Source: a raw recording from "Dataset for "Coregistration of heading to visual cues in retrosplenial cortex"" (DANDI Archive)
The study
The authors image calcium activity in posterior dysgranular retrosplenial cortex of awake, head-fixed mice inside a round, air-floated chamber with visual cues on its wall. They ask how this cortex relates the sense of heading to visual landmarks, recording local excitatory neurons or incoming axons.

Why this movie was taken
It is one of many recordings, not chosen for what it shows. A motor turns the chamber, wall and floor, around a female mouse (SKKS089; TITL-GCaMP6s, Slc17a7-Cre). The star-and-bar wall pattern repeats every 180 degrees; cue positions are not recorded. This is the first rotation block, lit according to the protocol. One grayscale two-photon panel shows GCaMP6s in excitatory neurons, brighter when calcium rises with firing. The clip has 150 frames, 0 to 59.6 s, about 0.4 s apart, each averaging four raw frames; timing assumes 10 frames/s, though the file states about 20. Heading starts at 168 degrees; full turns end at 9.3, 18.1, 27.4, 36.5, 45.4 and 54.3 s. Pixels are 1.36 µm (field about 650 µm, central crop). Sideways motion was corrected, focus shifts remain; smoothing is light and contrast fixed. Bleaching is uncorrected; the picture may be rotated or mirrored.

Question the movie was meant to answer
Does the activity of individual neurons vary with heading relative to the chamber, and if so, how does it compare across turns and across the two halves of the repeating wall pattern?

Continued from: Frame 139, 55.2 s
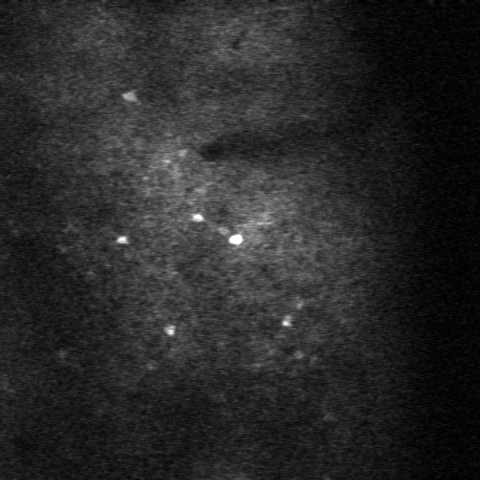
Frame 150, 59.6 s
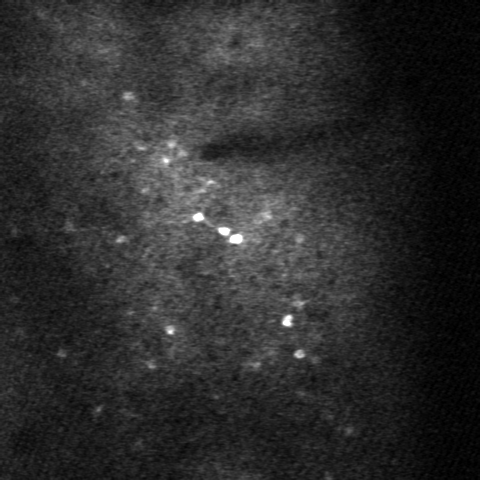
The neuron beside the clipped cell is starting another bout as the chamber passes the half-turn of its seventh turn. It is faint to 58.4 s, rises at 58.8 s, near 185 degrees, and saturates by 59.2 s, near 200 degrees. It switched on near 185 and 190 degrees and saturated near 200 and 205 degrees in the fourth and fifth turns, the closest repeat in the movie. With only weak signal through the first half of this turn, that supports a preference for one half of the pattern, although the third-turn onset was later and no bout came in the sixth.

The neuron farther down on the left fades steadily to 57.6 s, consistent with calcium clearance, while a lower-left cell, bright since the previous turn, strengthens until 57.6 s and then eases.

Focus drift is probably mixed in. A cell right of the clipped neuron brightens from 58.0 s, peaks at 58.8 to 59.2 s and falls, while the cell up and left dims for one frame. Weak somata left of the vessel and lower-right cells brighten with the background at 59.2 to 59.6 s, as near 41.2 s, so arousal or rotation-locked tissue movement could mimic tuning. Overall, activity varies with heading in a few cells, but tuning remains unproven.

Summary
Retrosplenial excitatory neurons are thought to combine visual landmarks with an internal heading estimate. Here the chamber turned around a fixed head, so visual flow changed without head-rotation signals. Firing was sparse and passed between small groups over seconds, as GCaMP6s rose quickly and usually faded over one to several seconds.

One of the two brightest neurons faded by 5 s and glowed again only weakly around 47–51 s; the other stayed clipped, hiding any modulation. A group left of the vessel shadow fired near 8, 18, 25–29, 34–37 and 44–49 s, mostly late in a turn or just past its end, with changing membership: the upper cell with the dendrite-like process joined only near 18 and 27.6 s. The group was quieter in between and skipped 50–55 s. The neuron beside the clipped cell was bright at 24.4–28, 32–35, 41.2–46 and from 58.8 s. Two cells up and left of it stayed bright across both halves of several turns. Several cells sometimes changed together with the background, so focus shifts or arousal probably shaped some apparent events.

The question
Partly. Activity varied during rotation, and a few cells recurred at similar headings. The best case is the neuron beside the clipped cell: it switched on about 185, 190 and 185 degrees into turns four, five and seven, and at 235 degrees in turn three, with no second peak in the opposite half. But it had no bout in turns one, two or six, and its bouts are accompanied by jumps of the background; in turns three, four and seven its rise began one frame before the jump, and a similar jump in turn six did not raise it. A lower-right cell rises in the same frames. The group left of the vessel also favoured one half, with onsets varying by tens of degrees. These cells suggest a broad preference for one half rather than twice-per-turn visual responses, but rotation-locked tissue movement or arousal remains possible, and seven turns are few. One soma at the end of the vessel shadow was active near 15 and again near 190–220 degrees of turn five, a weak hint of a response that repeats with the pattern. In rats, some retrosplenial cells are twofold-tuned in twofold-symmetric spaces and keep that pattern in the dark (PMC9761682), so such a response need not be purely visual.

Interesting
1. A thin process appears to join the neuron beside the clipped cell to the soma up and left of it at 33.2 and 59.6 s, when both are bright. It could be a dendrite of one of them, and they might share input. The line is faint and the coupling uncertain: the upper-left soma was bright at 22–24 and 52–58 s while its partner was weak or silent. A z-stack and lagged correlations would test this.

2. The lower-left neuron above the lowermost one became active later on three successive turns, near 30, 40 and 50 s, at about 105, 130 and 180 degrees. Without vestibular input, its heading estimate might slip against the chamber. But it then stayed bright and peaked at about 135 degrees in turn seven, and it also fired late in turn two, so steady slip is doubtful. In rats, visual landmarks kept preferred directions stable during rotation (PMC9770022). More turns, including darkness, and checking whether other cells slip together would test it.

3. The group left of the vessel and the neuron beside the clipped cell both skipped turn six. This could be a change in tuning, reduced arousal or defocus; defocus alone is unlikely, because by 52.4 s the clipped cell and its nearby process looked as they did in earlier bouts. Pupil tracking and a calcium-independent structural marker would separate them.

